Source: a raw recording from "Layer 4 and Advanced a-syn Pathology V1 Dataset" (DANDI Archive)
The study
Alpha-synuclein preformed fibrils, which seed Lewy-like aggregates, were injected into mouse primary visual cortex (V1). Neuronal calcium was then imaged in vivo, in layer 4 at 3-6 months and in another mouse line at an advanced stage.

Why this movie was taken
It is one of many runs collected to follow V1 activity after injection, and was not chosen for its content. It is a spontaneous activity run (session 5mpi-spont02) in live Scnn1a-Cre:GCaMP8s mouse 1152, 5 months after injection; the file does not say whether this mouse got fibrils or was a control. Two-photon imaging shows GCaMP8s, mainly in layer 4 excitatory neurons; it brightens when they fire and does not label aggregates. Left: fluorescence. Right: dF/F in the same field, against each pixel's 30th percentile in this clip, from 0% (black) to +74% (white), with extra smoothing and dim pixels damped; fine speckle is noise and embossed edges are tissue motion. Raw rate 10 Hz, 4 frames averaged, so 0.4 s per frame; 150 frames, 0-59.6 s, cut from a 3000-frame run. Frames were rigidly aligned; bleaching was not corrected. No stimulus is described. Scale not recorded; orientation may be rotated or mirrored.

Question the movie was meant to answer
What spontaneous calcium activity, if any, occurs in this field, in which places, when, and is any of it shared between cells?

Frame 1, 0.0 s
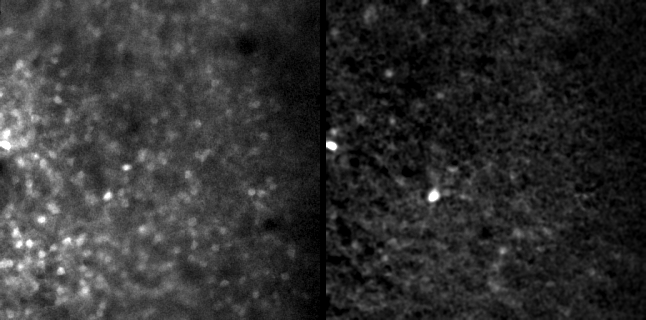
These are layer 4 excitatory neurons of mouse primary visual cortex, the cells that receive much of the thalamic input and pass it mainly to layers 2/3. When one fires, calcium enters through voltage-gated channels and binds GCaMP8s, which brightens within tens of milliseconds and fades over a few hundred as calcium is pumped out, so a signal lasting several 0.4 s frames probably means a burst or repeated spiking. With no stimulus described, activity should come from thalamic drive, recurrent excitation and brain state. The run asks how such activity is organised 5 months after injection; alpha-synuclein aggregates could disturb synapses or excitability, but this mouse's treatment is unknown and aggregates are unlabelled.

At the start the population is mostly quiet, with two neurons strongly active: one inside the field and one at its edge, both saturating the dF/F scale. A few others, including one well away from this pair, are only weakly raised. Many somata are bright in fluorescence yet dark in dF/F, including a compact cell close to the active interior one. Because dF/F compares each cell with its own baseline, these could be quiet cells with high resting calcium, much indicator or good optical access, or cells firing so steadily that they set their own baseline. The two strong cells are active together, but one frame cannot separate shared input from coincidence, nor show when either began.

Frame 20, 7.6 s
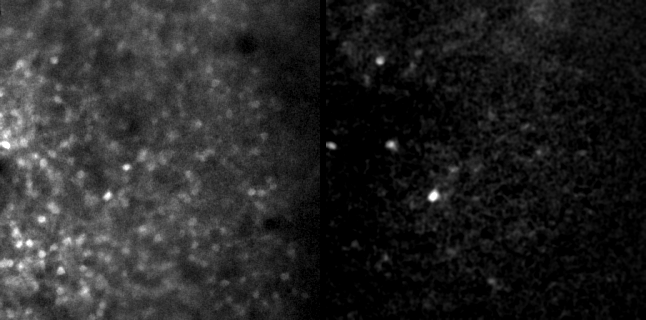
The two strong neurons are not locked together: each follows its own firing schedule, which weakens the idea that a shared drive explained their joint activity at the start. The interior cell's GCaMP8s signal falls to near baseline by about 4 s, climbs from 5 s and saturates again from 6.8 s, so it has probably ended one burst and begun another. The edge cell stays raised throughout this period, saturates again at 5-6 s, and is fading just as the interior cell peaks.

Around them, activity passes among scattered neurons. Several modestly active somata stand out at 2.4-4.0 s while the background is dark, including two deeper in the field. One between the pair is active from 4.0 to 5.6 s and then fades; a nearby cell and another farther away rise together at about 6 s, though one overlap cannot show a connection. The compact bright neighbour shows no clear rise.

The diffuse signal drops across the whole field at 2.0-2.4 s, stays low, and returns to its starting level in one step at 4.8 s. The fine pattern of resting somata holds through both changes, so neuropil activity falling and recovering is likelier than a focus shift.

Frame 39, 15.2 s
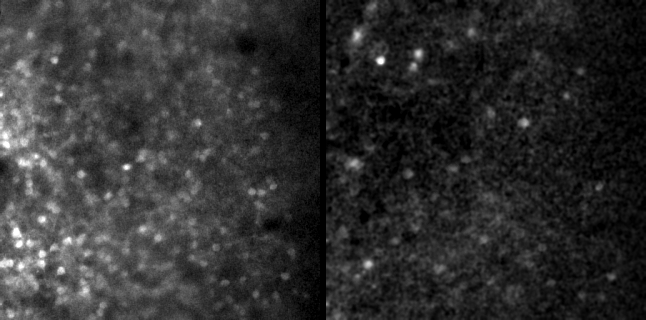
Activity shifts from the first active cells to a different set of layer 4 neurons. The interior neuron's GCaMP8s signal declines over several seconds, recovers modestly at about 13-14 s, and is weak again by 15.2 s. The decline is slower than the indicator alone should decay, so its firing probably tapered rather than stopping abruptly. The edge cell fades by about 11 s. The two neurons that rose together at about 6 s now part: the nearer one fades, while the farther one strengthens and saturates from 11 s, so their overlap was probably not a lasting link.

Several neighbours of this sustained cell also become active from about 11-13 s, some briefly and some still active at 15.2 s. Shared local input could explain this, but the onsets are staggered. Elsewhere, one neuron peaks near 11 s and decays within a few seconds, another stays raised from 11 s on, and a third brightens at 14-15 s.

The diffuse signal dips near 10 s, recovers by 11 s as several cells brighten, and dips again at 11.6-12.4 s while the sustained cell and others stay bright. The resting somata keep their pattern throughout, so changing neuropil activity, perhaps with brain state, fits better than a focus shift.

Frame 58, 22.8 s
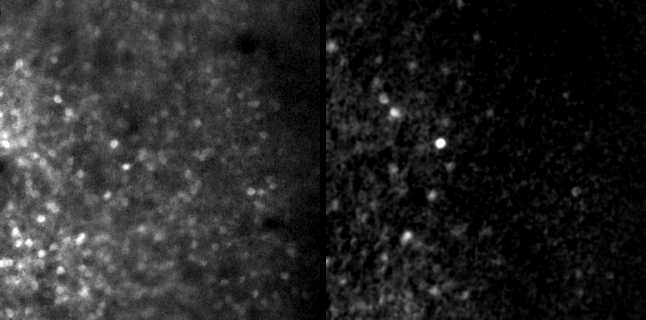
Activity passes to another set of layer 4 neurons, and the cluster active since about 11 s disbands. Its sustained cell fades from about 17 s and is lost by 19.2 s, while a farther cell has a short burst that peaks at 16.0-17.6 s.

By 19.2 s two separated neurons are active: an elongated one that saturates dF/F (perhaps two touching somata) and a weaker one. Both dim by 21.2-21.6 s and look brighter at 22.0-22.4 s. The weaker cell's second rise stands well above its surroundings, so it is probably a new burst, but much of the elongated cell's rebound is the diffuse signal returning in the same step, so their parallel course says little about common input.

Other cells follow their own timing. The original interior neuron begins another burst, saturating at 20.0-20.8 s and then decaying. A different neuron, beside the compact bright cell, is silent at 21.6 s, strong one frame later and saturated by 22.4 s; two other cells, including the weaker one above, brighten with it. This group is the clearest sign of shared drive so far. The compact cell itself shows only weak rises.

The diffuse signal falls after 16.8 s and flickers at a low level until 19.2 s, yet the elongated cell brightens from 18.8 s, so low neuropil signal, if that is the cause, does not silence every neuron.

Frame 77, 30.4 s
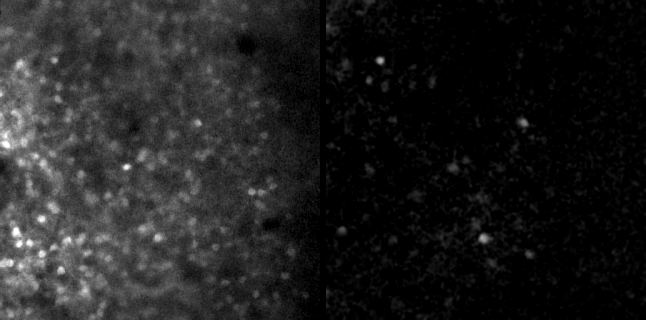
Firing passes again to a new set of layer 4 neurons, and by 30.4 s few cells are strongly active. The neuron beside the compact bright cell ends its burst, its GCaMP8s signal still strong at 24.0 s, lower at 25.2 s and nearly gone by 26.4 s. The elongated cell fades over the same seconds.

Two distant neurons then peak together at 24.8-25.2 s. Both have been active before: one is the edge cell of the opening seconds, the other the sustained cell of 11-16 s. The sustained cell is already rising at 24.4 s, one frame before the edge cell. The edge cell is nearly lost by 29.2 s, whereas the other stays raised through 30.4 s, too long for indicator decay alone, so it probably keeps firing. Their shared peak but different onsets and durations fit a brief common drive or coincidence.

Farther from the edge, two separated neurons strengthen by 30.0 s, one fairly steadily, the other intermittently and already falling at 30.4 s. The compact cell stays weakly raised.

The diffuse signal rises broadly at 24.8-25.2 s and flickers afterwards. Embossed edges show that the tissue is slightly displaced then, but less than one pixel, which could not brighten the whole field; a neuropil-wide event is plausible.

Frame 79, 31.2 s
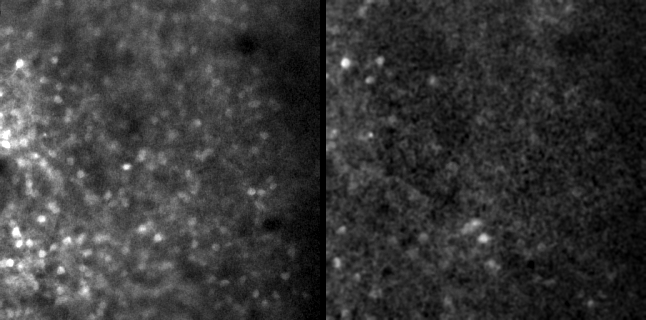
A field-wide brightening appears between 30.8 and 31.2 s, within a single 0.4 s step, as a few layer 4 neurons switch on. GCaMP8s is fast enough to report synchronous input to the neuropil that quickly, perhaps from a change in brain state. The resting somata keep their positions and fine pattern across the step, so a focus shift is unlikely to explain it, although a general change in brightness cannot be ruled out.

One neuron near the field edge goes from weak to near saturation in that step, far above the diffuse rise, so a burst onset is likely. An elongated profile beside a persistently active neuron also strengthens, after only a faint rise at 30.8 s, while that neighbour gains little beyond the background. Other cells do not join: one well inside the field had largely faded by 30.8 s, before the brightening, and another near the newly active edge neuron gains less than its surroundings. Activity is therefore not rising uniformly, and one frame cannot establish a shared drive.

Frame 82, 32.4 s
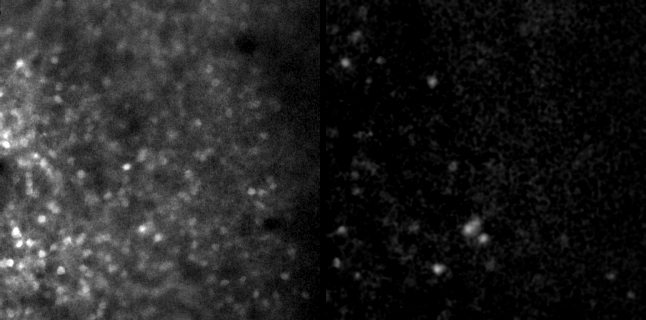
Layer 4 firing spreads to a few more neurons while the field-wide signal peaks at 31.6 s and then collapses. A neuron below the elongated profile, only modestly above its surroundings at 31.6 s, saturates at 32.0 s as the diffuse signal is already falling, so this is probably a real burst rather than neuropil contamination. The elongated profile strengthens to 32.0 s as its brightest part shifts from one end to the other, supporting two touching somata that fire at different times. Farther away, another neuron rises by 31.6 s and stays moderately active, while the edge neuron that switched on at 31.2 s weakens.

These onsets around the diffuse peak fit a brief shared drive, but they are staggered and involve few cells. By 32.4 s the background is nearly black, after two almost equal falls at 32.0 and 32.4 s. The somata keep their fine pattern through the collapse, so neuropil activity subsiding is likelier than a focus shift; a brightness change remains possible and may account for some of the simultaneous dimming of active somata.

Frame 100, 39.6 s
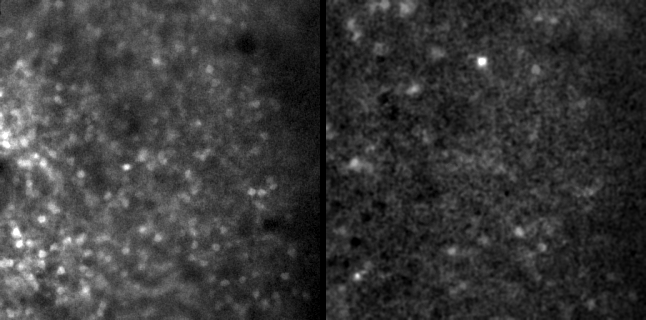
Layer 4 neurons join a loosely shared event at 33.2-34.4 s, then firing passes to a new pair while the elongated profile and its neighbour end their bursts. Several separated cells in both the bright and the dim tissue peak close to 34.0 s, with the diffuse signal high, and most fade by about 35 s. Their common timing suggests brief shared drive, although part of the rise is background. The elongated profile and its neighbour are weak or declining at 33.6 s and much reduced by 34.8 s, so their dimming reflects calcium clearance after firing slowed, not just the earlier field-wide drop.

One new neuron rises by 33.6 s, is strong by 34.8 s and still saturates dF/F at 39.6 s. Six seconds far exceeds indicator decay, so it probably keeps firing. A second, some distance away, starts about a second later, peaks near 35 s, then declines from 37.2 s and is weak by 39.6 s. Their staggered starts and separate endings fit partly shared drive or coincidence. Both stay bright against the dark background of 35-36 s and again at 37.2 s, so neuropil contamination cannot explain them.

The diffuse signal rises again by 39.6 s, when several other cells look modestly raised. Dark patches then are mostly recently active somata sitting below their own raised baselines, not displaced tissue.

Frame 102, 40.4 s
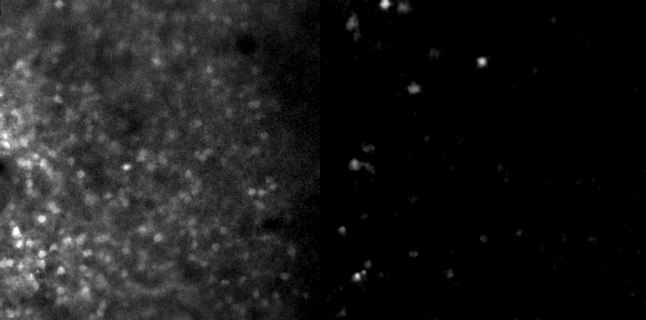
The diffuse signal falls in two steps, by about half at 40.0 s and almost completely by 40.4 s, while a few layer 4 neurons keep firing through it. GCaMP8s clears fast enough for a sudden drop in neuropil activity to look like this, as in a shift to a quieter network state. The somata keep their fine pattern across the loss, which argues against a focus change, although raw fluorescence dims nearly everywhere and a general brightness change remains possible.

The neuron active since about 33.6 s stays strong, dimming at 40.4 s. A neuron at the field edge goes from modest to saturated at 40.0 s, and one inside the field also strengthens. Both rise as the background falls, so neuropil contamination cannot explain them, and they probably began or intensified bursts together. Several neurons modestly raised at 39.6 s fade with the background, so much of their apparent activity was probably shared diffuse signal. The "population-wide" rise therefore included only a few clearly firing cells.

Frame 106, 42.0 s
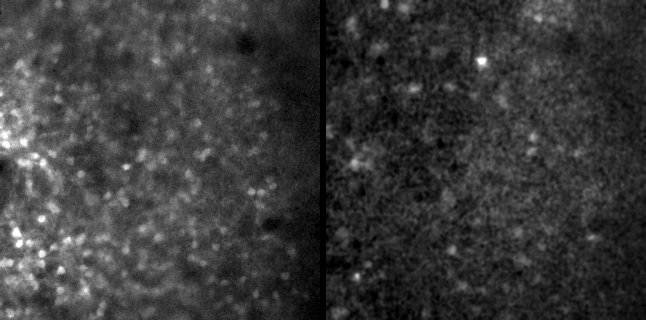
The diffuse GCaMP8s signal rebuilds over about 1.6 s, starting faintly at 40.8 s and still rising at 42.0 s, while the persistently active layer 4 neuron is strong again by 41.2 s and stays there. That gradual, uneven return, weaker over the brightest tissue, fits neuropil activity recovering; the tissue shows no matching jump in position or fine pattern. What drives it cannot be told, because behaviour was not shown.

Few neurons join strongly. Two close neighbours well inside the field brighten modestly, one by 41.2 s and the other at 41.6 s, and both persist, probably with weak firing. A patch wider than a soma also brightens near the field edge from 41.2 s; it contains two cells that were active at 33-37 s, perhaps with local neuropil. The edge neuron that saturated at 40.0 s fades as the background rises, so its burst is probably ending independently of this recovery.

One cell is losing calcium instead. The compact cell, bright in raw fluorescence since the start, now stands out from its surroundings about a quarter less than it did up to 36 s, while its resting neighbours hold.

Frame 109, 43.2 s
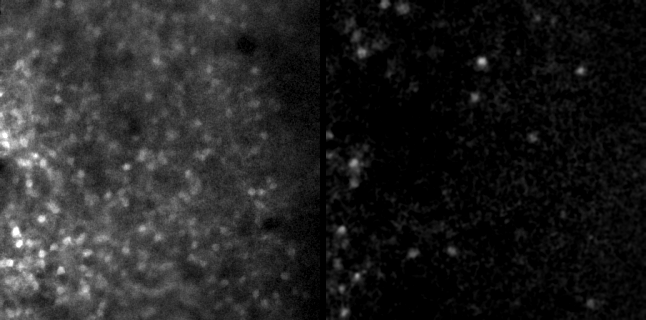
The diffuse GCaMP8s signal falls again, stepwise over about 1.2 s, and a sparse set of layer 4 neurons stays active as it goes. A graded decline suits waning neuropil activity, and the somata keep their pattern through it, so focus drift is unlikely to be the main cause.

Two neurons strengthen against this fall, so they are probably starting bursts. One near the field edge, barely visible at 42.4 s, is clear by 42.8 s and stays raised. The other, close to the persistent neuron, rises at 42.4 s and also holds. Two more become clear only at 43.2 s, one of them in the brighter tissue. The onsets are staggered, which argues against a single synchronous drive.

The persistent neuron loses saturation by 43.2 s, partly perhaps with the background. Of the two close neighbours I called persistent, one is lost by 42.8 s, so its rise was brief or largely diffuse signal. The broad patch fades too, consistent with neuropil or out-of-focus cells. The compact cell keeps dimming in raw fluorescence and now shows about 60% of its early contrast, probably because its own calcium is falling.

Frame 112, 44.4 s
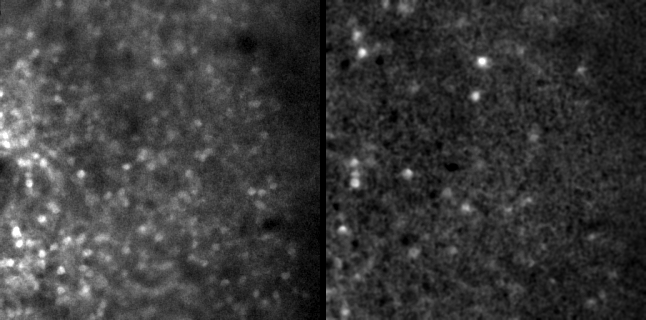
The diffuse GCaMP8s signal turns upward after 43.6 s and spreads across the field by 44.4 s, when more layer 4 neurons join the active set. Recovering neuropil activity could do this. Several dark soma-sized patches appear in dF/F, but they mark cells below their own baselines: three are neurons that burst earlier and are now silent, and one is the compact cell, whose raw contrast has fallen by about 40% since 36 s while its resting neighbours have not changed. Its steady early brightness may have been tonic firing that is now ending.

The persistent neuron saturates again and its close neighbour strengthens above its 43.2 s level, so both probably keep firing. Well apart from them, one neuron that was silent at 44.0 s is strong at 44.4 s, and its soma brightens in raw fluorescence too, which makes a burst onset likely. A second, weaker cell appears in that same step. Their joint onset with the diffuse rise fits brief shared drive.

In the brighter tissue, the lower of two stacked somata strengthens from 44.0 s, before those onsets. Meanwhile one neuron near the far edge fades, as do two separated cells deeper in the field, so recruitment remains selective.

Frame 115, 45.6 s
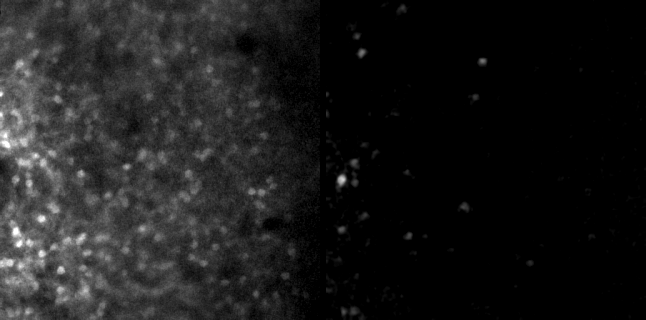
Layer 4 firing passes to a neuron beside the stacked somata in the brighter tissue, while most of the recently active cells fade. The new cell is not evident at 44.8 s, appears at 45.2 s and becomes the strongest by 45.6 s, as the diffuse signal vanishes. Its soma also appears in raw fluorescence, so a burst onset is likely.

The apparently recruited neuron at 44.4 s, well apart from the persistent cell, stays strong at 44.8 s but falls by 45.2 s, before the main background loss, so it probably fired only briefly. The stacked pair weakens from 44.8 s. The persistent neuron dims from 45.2 s, but because its largest drop comes with the background, it may still be firing.

The diffuse signal dips, partly returns unevenly at 45.2 s, then is lost in one step. The uneven return favours changing neuropil activity. A lower-field soma that was below its baseline at 44.4 s rises at 45.2 s; it lies at the elongated profile active at 19-23 s, so it has probably resumed weak firing rather than moved into view. The compact cell has now lost about half of its early raw contrast.

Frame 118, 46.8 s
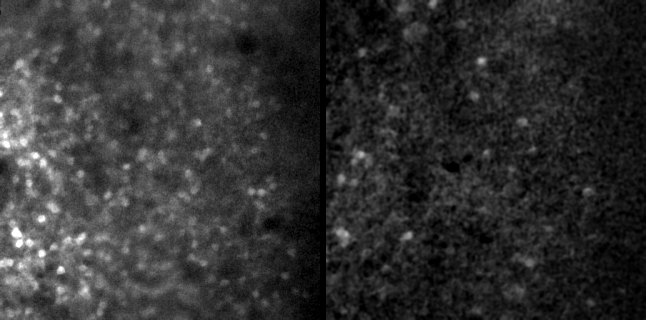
The neuron beside the stacked somata winds down its burst as other layer 4 cells take over and the diffuse GCaMP8s signal rebuilds. That neuron is still strong at 46.0 s but clearly dimmer by 46.4 s, while the background is rising, so its fall probably reflects calcium clearance after firing slowed. Farther along the same bright tissue, two touching somata strengthen at 46.0 s and hold from 46.4 s. They start while their surroundings are still dark, so a local burst is likely.

The diffuse signal returns over about 1.2 s, first in the dimmer tissue and only by 46.8 s in the brightest. Two separated neurons become clear in that last step, and one also brightens in raw fluorescence, which fits selective recruitment by a shared drive. The dark dF/F patch at 46.8 s is the compact cell: it remains in place and visible, at about half its early raw contrast, and does not change further as the background rises. It was already this dim at 45.6 s, so it gives no evidence that focus or tissue movement produced the recovery; changing neuropil activity is the better explanation.

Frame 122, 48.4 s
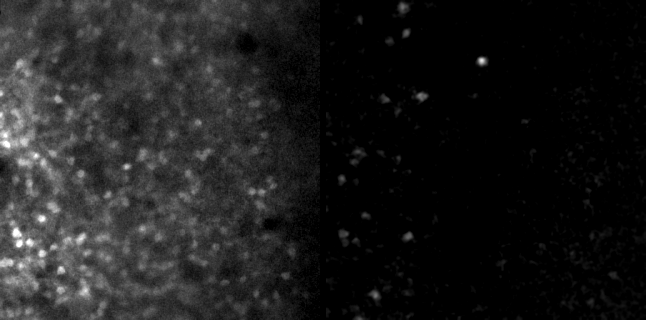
A few layer 4 neurons keep firing, and several start new bursts, while the diffuse GCaMP8s signal peaks at 47.2 s and drains to almost nothing by 48.4 s. At least two cells near the field edges brighten sharply with that peak, at 47.2 and 47.6 s, and then fade, as a brief shared drive could produce. Two neighbours well inside the field switch on one after the other. The first appears at 47.2 s as a ring, consistent with indicator excluded from the nucleus, and is fading by 48.4 s; the second becomes clear at 47.6 s and holds. Staggered onsets and separate endings argue against a tightly shared drive. The neuron active since about 33.6 s, weaker since 45.6 s, strengthens from 48.0 s against the dark background, so it has probably intensified its firing.

The compact cell recovers part of its lost raw brightness at 47.2-48.0 s and then dims again. It stays below its clip baseline, so dF/F shows nothing, yet the raw signal behaves like a short return of activity in that cell. The diffuse rise and fall, uneven and stepwise, fits neuropil activity building and quieting.

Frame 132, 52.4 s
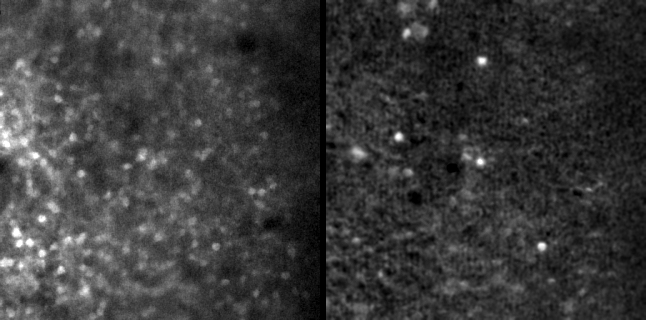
Layer 4 firing passes to another scattered set of neurons, while the cell active since about 33.6 s stays strong through 52.4 s. That lasts far longer than GCaMP8s decay alone, so the cell probably keeps firing. A neuron in the brightest tissue is strong at 49.2-50.4 s, then fades by 51.6 s, as does a weaker cell beside it.

By 51.2 s, two separated neurons have switched on, and an elongated profile, faint at 50.4 s, has strengthened. All three stay bright at 51.6 s as the background falls, so neuropil contamination cannot explain them. Their close onsets fit a brief shared drive or coincidence. The two neurons persist to 52.4 s while the elongated profile weakens against the rising background. Another neuron, not evident at 51.6 s, saturates by 52.4 s, so recruitment is staggered.

The diffuse signal rises and falls repeatedly, returning by 52.4 s. One of the dark soma-sized patches seen then is the compact cell, still at about half its early raw contrast, and most others are somata low in their own range, so they do not by themselves point to displacement. Slight embossing shows a sub-pixel tissue shift, too small to brighten the whole field, so neuropil activity remains the likelier source of this rise.

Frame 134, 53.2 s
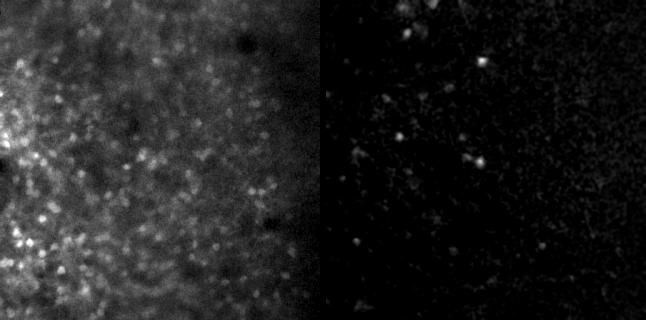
The layer 4 network loses its diffuse GCaMP8s signal again, in two steps at 52.8 and 53.2 s, while a few neurons outlast it. The two strongest, one beside a weaker close neighbour and the other the neuron active since about 33.6 s, stay bright against a nearly black background, so both are probably still firing. A third, in the brighter half of the field, dims mainly in the second step; part of that is the shared loss, so its firing may only be tapering.

One neuron in the dimmer tissue behaves differently: near saturation at 52.4 s, it is clearly weaker at 52.8 s and nearly lost by 53.2 s, and its soma dims in raw fluorescence too. That falls faster than its strong companions and suits calcium clearance after a short burst. A weak cell among the brightest somata instead strengthens slightly at 52.8 s and is still faintly present at 53.2 s, perhaps with modest firing.

The graded loss fits neuropil quieting, since the resting somata keep their pattern across it. Cells leave it at different times, so activity is only loosely shared.

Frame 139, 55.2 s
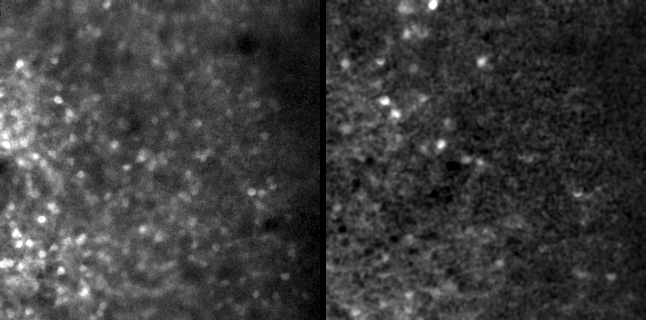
Layer 4 firing passes to a new set of neurons, several of which switch on while the diffuse GCaMP8s signal is low or absent. A neuron at the field edge jumps from weak to saturated at 53.6 s and stays there. The neuron beside the compact cell, last seen bursting at 22-25 s, was silent at 53.2 s, appears at the same time and strengthens through 54.8 s. Two close neighbours follow, one faintly raised from the start and the other emerging at 54.0 s. Both build together to 54.8 s, and their somata brighten in raw fluorescence. These neighbours were also active with that same interior neuron at 22-24 s, so the three have now come on together twice. That makes shared input or a recurring ensemble more plausible than a single overlap did.

Both strong cells from 53.2 s dim: the one with a weaker neighbour is faint by 54.4 s, so its burst is probably ending, while the persistently active one declines more slowly.

The diffuse signal flickers at 53.6 s, vanishes, then returns broadly by 55.2 s. Dark patches appear with it mostly at somata below their own baselines, including the compact cell and the interior neuron that burst in the first seconds. Crescent edges show a sub-pixel tissue shift, which may add to the small rebounds of both fading cells but is unlikely to produce the broad return.

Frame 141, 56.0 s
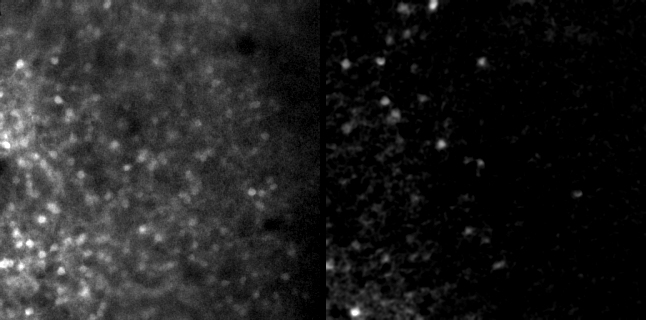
The layer 4 network loses its diffuse GCaMP8s signal once more, largely in the dimmer tissue by 55.6 s and almost everywhere by 56.0 s, while a scattered set of neurons outlasts it. The field-edge neuron stays bright, so it is probably still firing. The two close neighbours that built up together now dim together, falling clearly by 56.0 s; this keeps shared local input possible, but part of their drop is the field-wide loss.

Other neurons go against the fall. One low in the brightest tissue strengthens at 55.6 s and is the strongest there by 56.0 s, a probable burst onset. A soma deep in the field, the same one that was strong beside a weaker neighbour at 53.2 s, peaks at 55.6 s and is mostly gone one frame later, so a brief second event is likely.

Crescent edges change between these frames, showing small tissue shifts of less than a pixel. They distort cell outlines but the resting somata keep their pattern, so the diffuse loss is better explained by neuropil quieting, first in the dimmer tissue.

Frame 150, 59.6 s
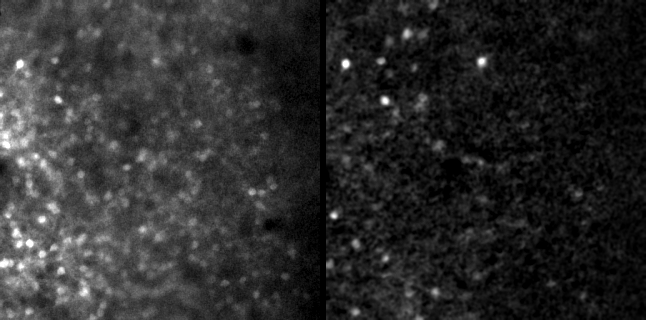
Layer 4 firing becomes more widely shared than at any earlier time, then thins. At 56.8-58.4 s about twenty scattered sites are active together, against a typical seven, and more than their separate schedules would usually produce by chance. Among them are a neuron near the field edge that first switched on at 31.2 s and now saturates to the end, and several cells in and beside the bright tissue. This fits a common drive or brain-state change, although their onsets spread over a few seconds.

Two close neighbours, the pair that dimmed together at 56.0 s, rebound strongly by 56.8 s, then part: one saturates through 59.2 s and is still bright at 59.6 s, while the other weakens and is faint by then. The field-edge neuron that was bright at 56.0 s fades from 57.2 s, and an interior neuron declines after 57.6 s. One cell in the bright tissue switches on strongly at 58.0 s and persists when the diffuse GCaMP8s signal is almost absent. The isolated neuron active since about 33.6 s strengthens again by 59.2 s.

The diffuse signal still comes and goes; small tissue shifts are most evident now but stay below a pixel. Over this clip, spontaneous firing was mostly sparse and staggered, with occasional shared episodes; without treatment information, it cannot be linked to alpha-synuclein pathology.

